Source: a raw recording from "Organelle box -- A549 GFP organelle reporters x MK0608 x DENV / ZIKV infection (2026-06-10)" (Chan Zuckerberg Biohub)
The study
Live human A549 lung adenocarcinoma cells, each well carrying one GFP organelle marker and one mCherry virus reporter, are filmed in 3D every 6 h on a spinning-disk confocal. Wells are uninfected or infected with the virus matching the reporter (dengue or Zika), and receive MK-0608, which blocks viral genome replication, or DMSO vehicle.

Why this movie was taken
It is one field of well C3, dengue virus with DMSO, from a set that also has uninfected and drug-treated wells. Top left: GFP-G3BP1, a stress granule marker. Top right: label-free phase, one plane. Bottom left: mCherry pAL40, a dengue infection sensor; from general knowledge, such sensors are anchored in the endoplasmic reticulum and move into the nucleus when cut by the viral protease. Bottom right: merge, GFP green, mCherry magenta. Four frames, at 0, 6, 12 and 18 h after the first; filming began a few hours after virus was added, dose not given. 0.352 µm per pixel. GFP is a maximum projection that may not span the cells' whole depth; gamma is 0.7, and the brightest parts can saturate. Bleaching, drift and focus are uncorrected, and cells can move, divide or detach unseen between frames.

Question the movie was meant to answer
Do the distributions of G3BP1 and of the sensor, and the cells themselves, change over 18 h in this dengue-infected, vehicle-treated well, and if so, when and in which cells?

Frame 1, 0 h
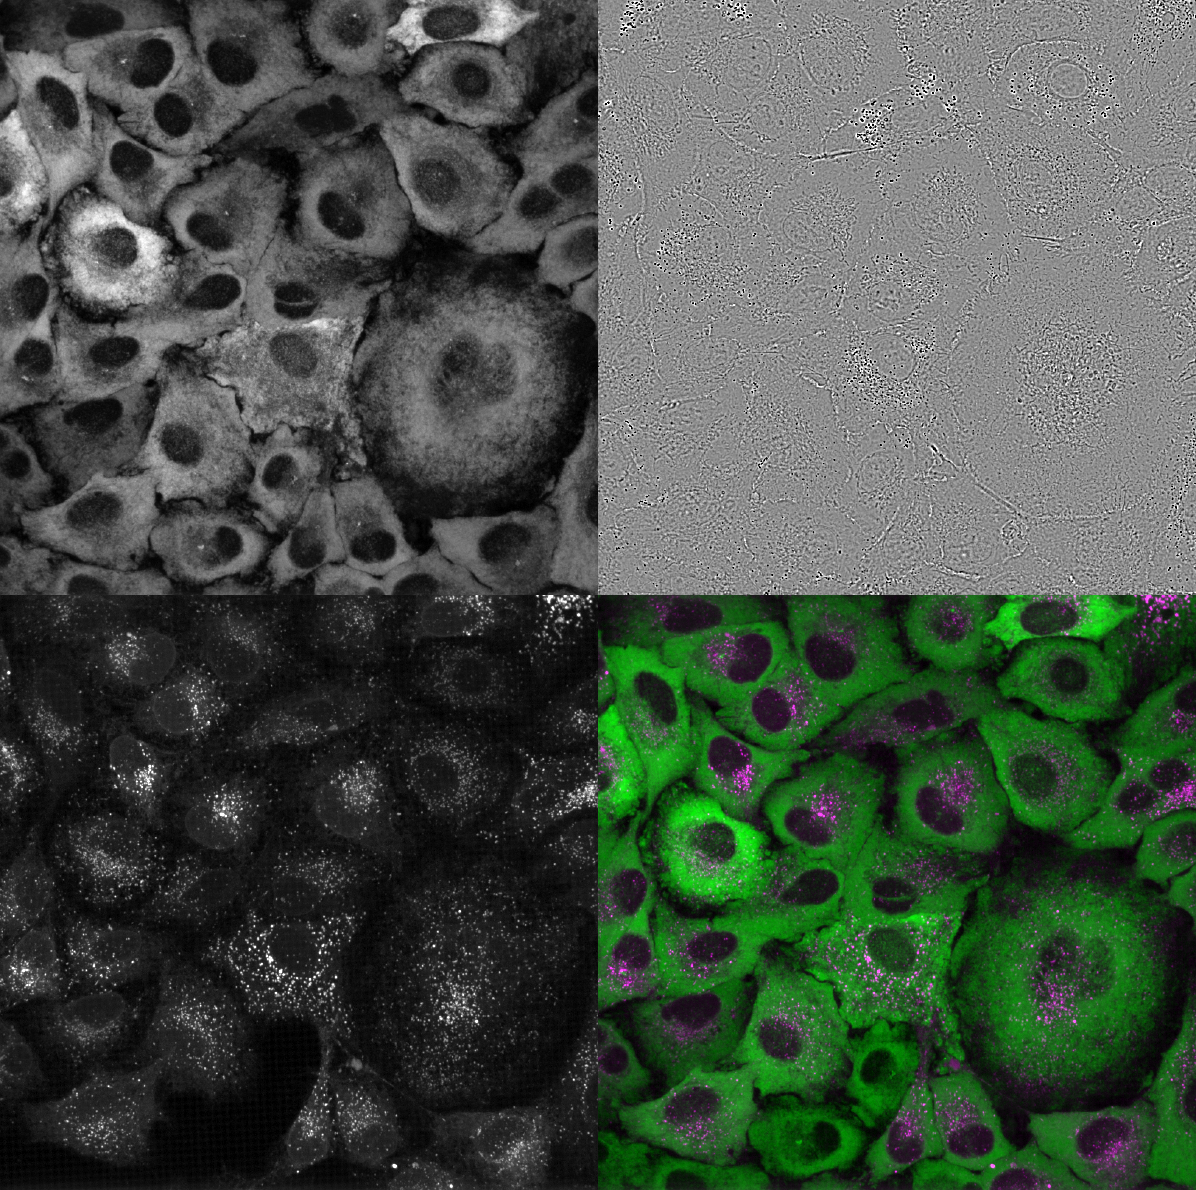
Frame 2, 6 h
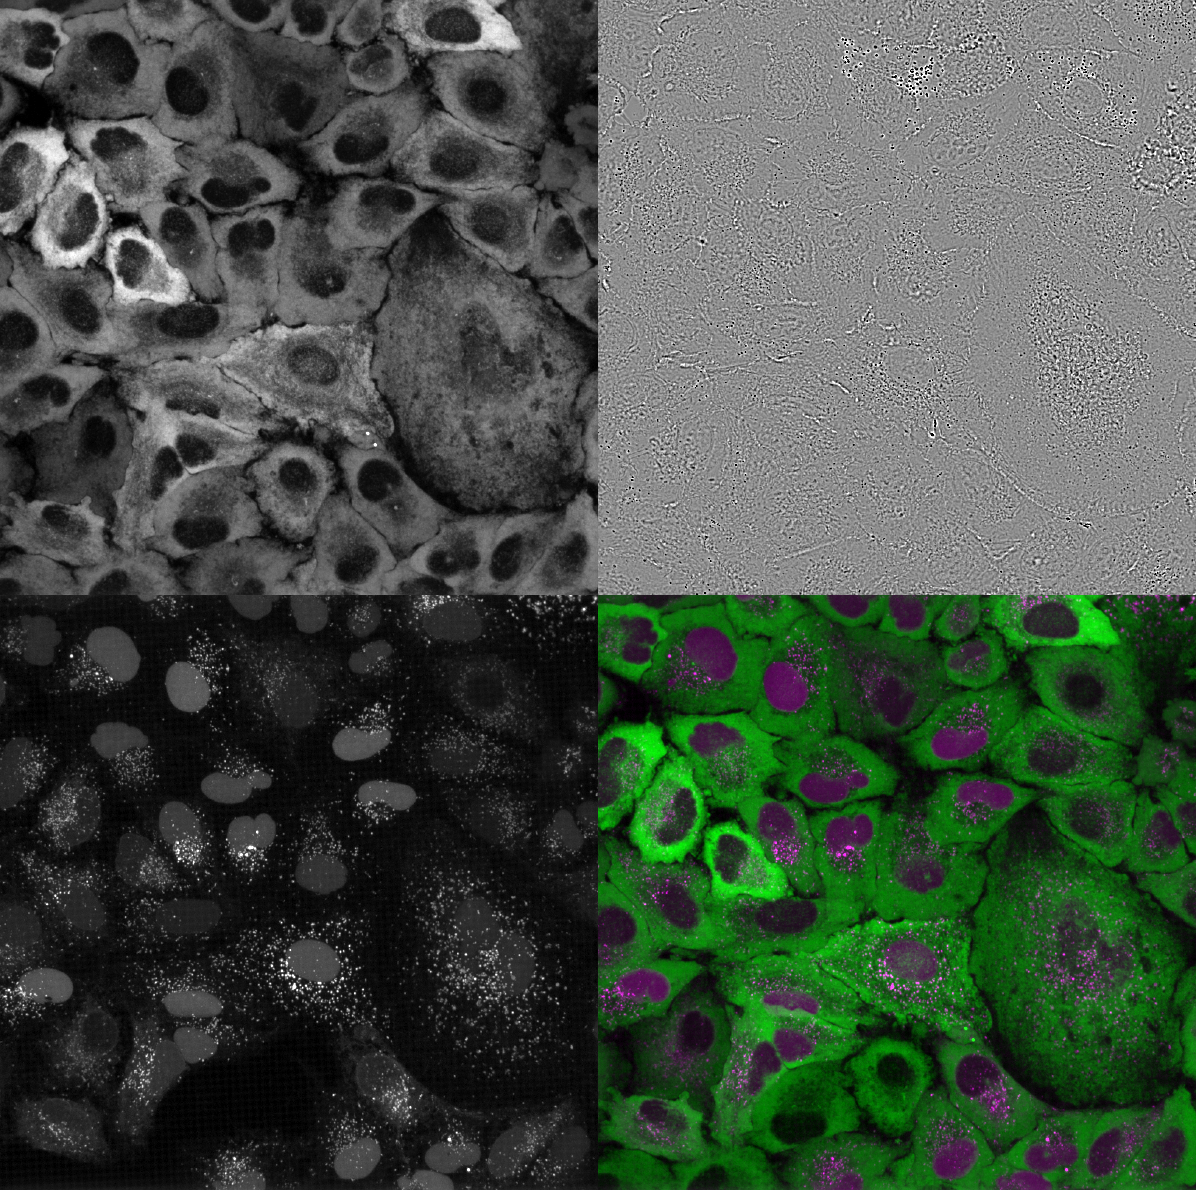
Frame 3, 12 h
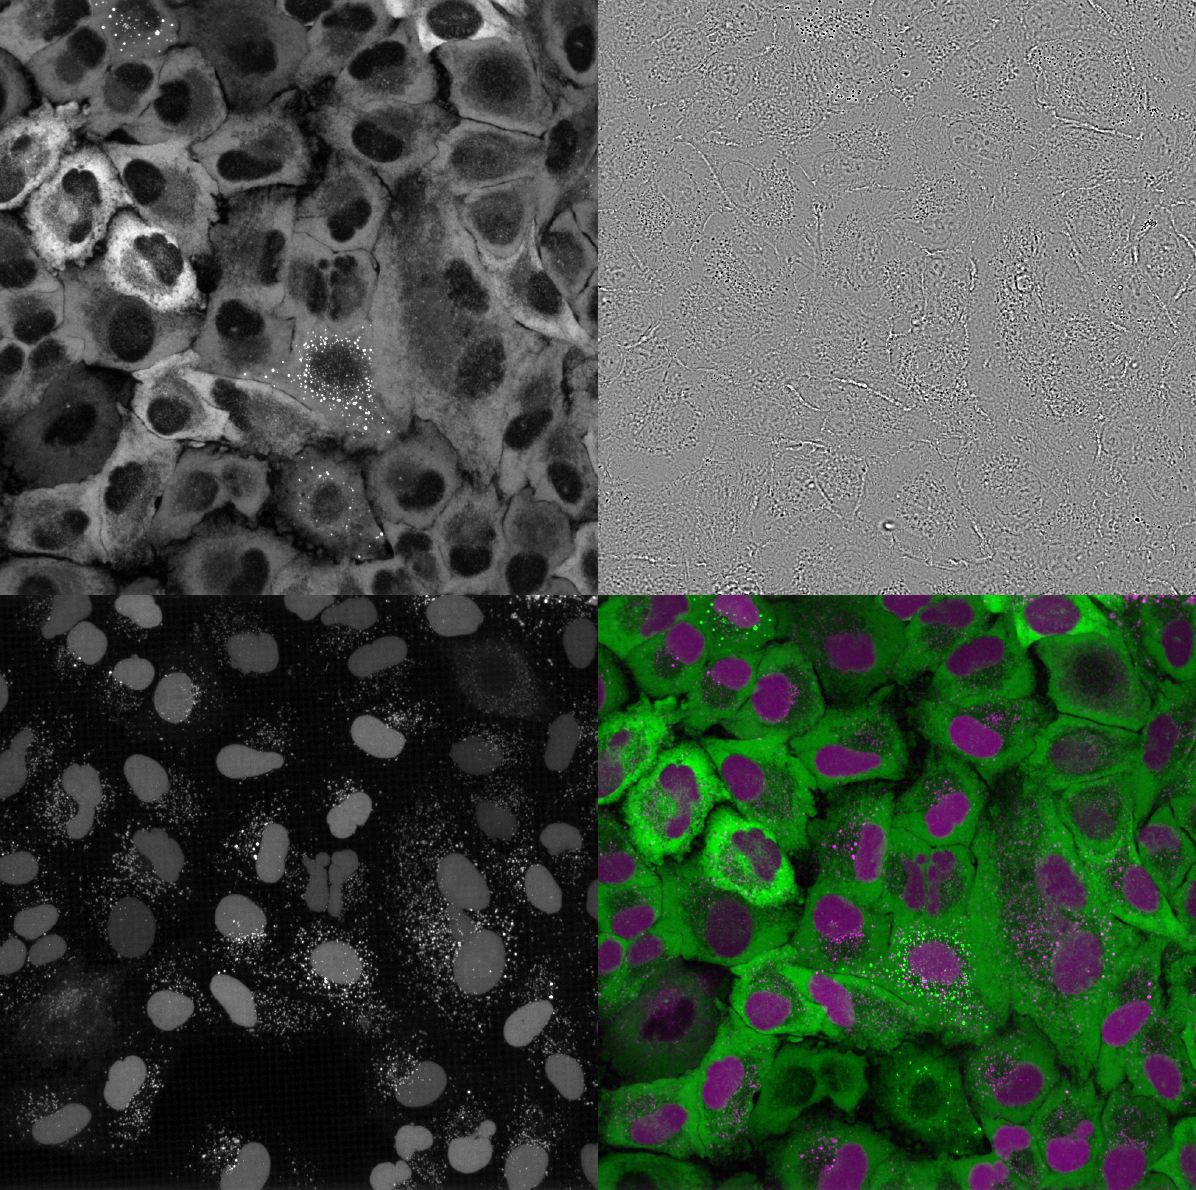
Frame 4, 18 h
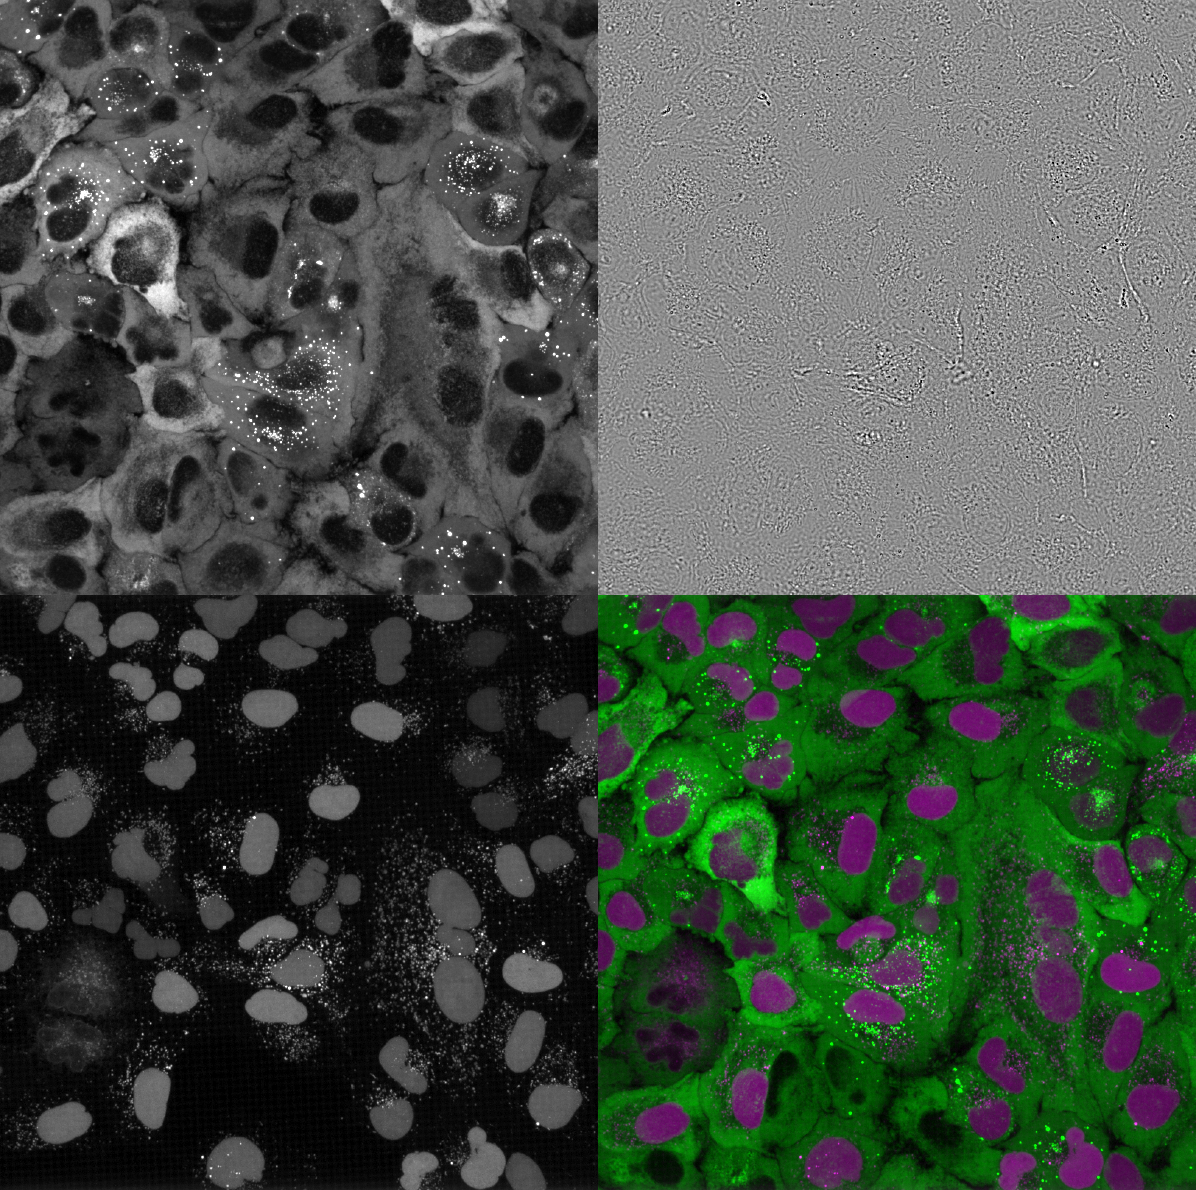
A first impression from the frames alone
G3BP1 condensation spreads hours after dengue protease has already filled most nuclei with sensor. Seen: about half the nuclei are sensor-positive at 6 h and the large majority at 12 h, yet only three cells clearly carry G3BP1 condensates at 12 h; at least twenty do at 18 h. Notes on the companion fields report no such spread in uninfected wells and only rare condensates with MK-0608. Inference: viral translation alone does not trigger condensation. Cells may need to pass a threshold of accumulated or exposed double-stranded RNA, or an early viral block on granule assembly may fail. Many flavivirus studies report few stress granules, so a late wave across about a third of the field is worth quantifying. Six-hour sampling means transient early granules could have been missed.

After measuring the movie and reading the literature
Dengue-infected cells form G3BP1 droplets after protease signal
In one well of dengue-infected lung cells, none of 54 cells whose nuclei held the cut protease reporter at 6 h had G3BP1 droplets, against 13 of 131 at 12 h and 30 of 148 at 18 h, an order that fits a known late response to viral RNA, whose cause was not tested here.

The claim kept is narrow. In three fields of one dengue/vehicle well, G3BP1 granules were found in 0 of 54 sensor-filled nuclei at 6 h, 13 of 131 at 12 h and 30 of 148 at 18 h. The tests that would give a cause, RNase L, PKR and dsRNA status and imaging at minutes, cannot be run here.

The first reader's sequence is real. In the main field 16-21 of 47 reporter nuclei are filled at 6 h, 37-42 of 52 at 12 h and 47-51 of 62 at 18 h, depending on strictness, while nuclei with five or more puncta number 0, 0, 3 and 18, as the eye agrees. One distinctive cell shows the order directly: filled without granules at 6 h, filled with granules at 12 and 18 h. For all others the delay is inferred from counts.

Several measurements weaken it. The steep late burst is in the main field only; the other two rise 9 to 12 and 8 to 9 between 12 and 18 h. Seven of 20 granule-bearing objects at 12 h and nine of 39 at 18 h lack a filled nucleus, partly reporter-negative cells, partly segmentation error. Among brighter nuclei the 6 h zero is only 0 of 22. The looser filling rule behind the pools checks of 336 mock nuclei filled. The projection may hide early granules or overlay neighbours, but mock cells filmed alike never reached the granule criterion.

The interpretation is partly supported. That filling can precede condensation is seen. That viral translation alone cannot trigger it is not shown, because MK-0608 also delays the sensor: its filled nuclei at 18 h match vehicle at 6 h, with granules similarly rare (3/85 v 0/54). Compared at equal time or at a low sensor cut-off the drug does lower granules (1/44 v 27/130; 2/91 v 14/132), but not clearly at higher cut-offs. Sensor level within a time point does not predict granules.

The likeliest biology is ordinary: dsRNA from replication activates RNase L or PKR, unevenly and later than a sensitive reporter. A549 cells with RNase L form small bodies rather than stress granules, such bodies are reported for dengue, and RNase L activation in dengue-infected A549 cells is heterogeneous. The nearest paper, PMC10830107, reports granules in 40% of WNV-infected and 10% of ZIKV-infected cells at 24 h. What remains new is only the paired live order of reporter and G3BP1 in dengue. The record has no paper.

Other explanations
1. Detection lag alone: the sensor scores early infection and granules late infection, with no special threshold. Overlaps the best explanation; about 65% that it suffices. Would need lag per cell at minutes, not available. 2. Early viral block that later fails: about 10%. A review says flaviviruses do not inhibit G3BP1, but abstracts describe flavivirus granule disassembly. Not testable here. 3. MK-0608 showing a replication requirement beyond delay: undecided. At 18 h its filled nuclei match vehicle at 6 h (sensor median 0.148 v 0.145; granules 3/85 v 0/54, p=0.28); against vehicle at 12 h (13/131) p=0.11. For the requirement: 18 h v 18 h at sensor >=0.15, 1/44 v 27/130, p=0.003; 18 h MK v 12 h vehicle at >=0.10, 2/91 v 14/132, p=0.017, but at >=0.15, 1/44 v 13/100, p=0.06, and at 18 h >=0.20, 1/21 v 20/84, p=0.07. 4. Transient granules missed: about 10%; 0/54 filled nuclei at 6 h and persistence in one cell argue against, but 6 h sampling cannot exclude short pulses. 5. Culture stress, crowding or GFP-G3BP1 overexpression: about 5%; mock stays at 0 cells with >=5 puncta in four frames. 6. Focus, bleaching or projection artefact: <3%.

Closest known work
Nearest: PMC10830107 (opened in part): infected A549 at 24 h, 40% of WNV-infected and 10% of ZIKV-infected cells with stress granules, nearly all p-eIF2alpha positive; the ZIKV figure legend states RNase L-knockout A549. Same: a minority of infected A549 cells condense G3BP1. Differs: other viruses for those counts, fixed cells, no protease reporter. PMC8177694 (opened in part): dengue in A549, 48 h; RNase L active in most but not all infected cells while viral RNA and NS3 persist. No live G3BP1 timing in the parts read. PMC7008361 (opened in part): live imaging of RLBs in A549 after poly(I:C), in 87% of cells, mean 261 min; synthetic dsRNA. PMC11234502 (review, opened in part): RLBs in dengue, Zika and West Nile infection. PMC13336449 (opened in part): sfRNA and RLBs with DENV/ZIKV in A549. PMC9640912 (abstract only): live dengue protease-cleaved reporter; no G3BP1 mentioned there. PMC8857493 (title and abstract only): flavivirus-induced granule disassembly. Left as new: only the paired live order of protease reporter and G3BP1 in dengue-infected cells, not found in these searches.

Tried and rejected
A raw spot count gave many cell-border false positives; a compactness filter left 27-36 per mock frame. Absolute nuclear sensor alone called 28-36% of mock nuclei positive because ER signal overlies nuclei; a contrast rule cut this to 39/336, a stricter one to 0/336. Sensor level as predictor of granules: no consistent relation. Not run: pooled granule fractions under the strict rule; full-field tracking (one distinctive cell only). Not testable here: RNase L/PKR state, dsRNA, granule identity, lag per cell, other wells.

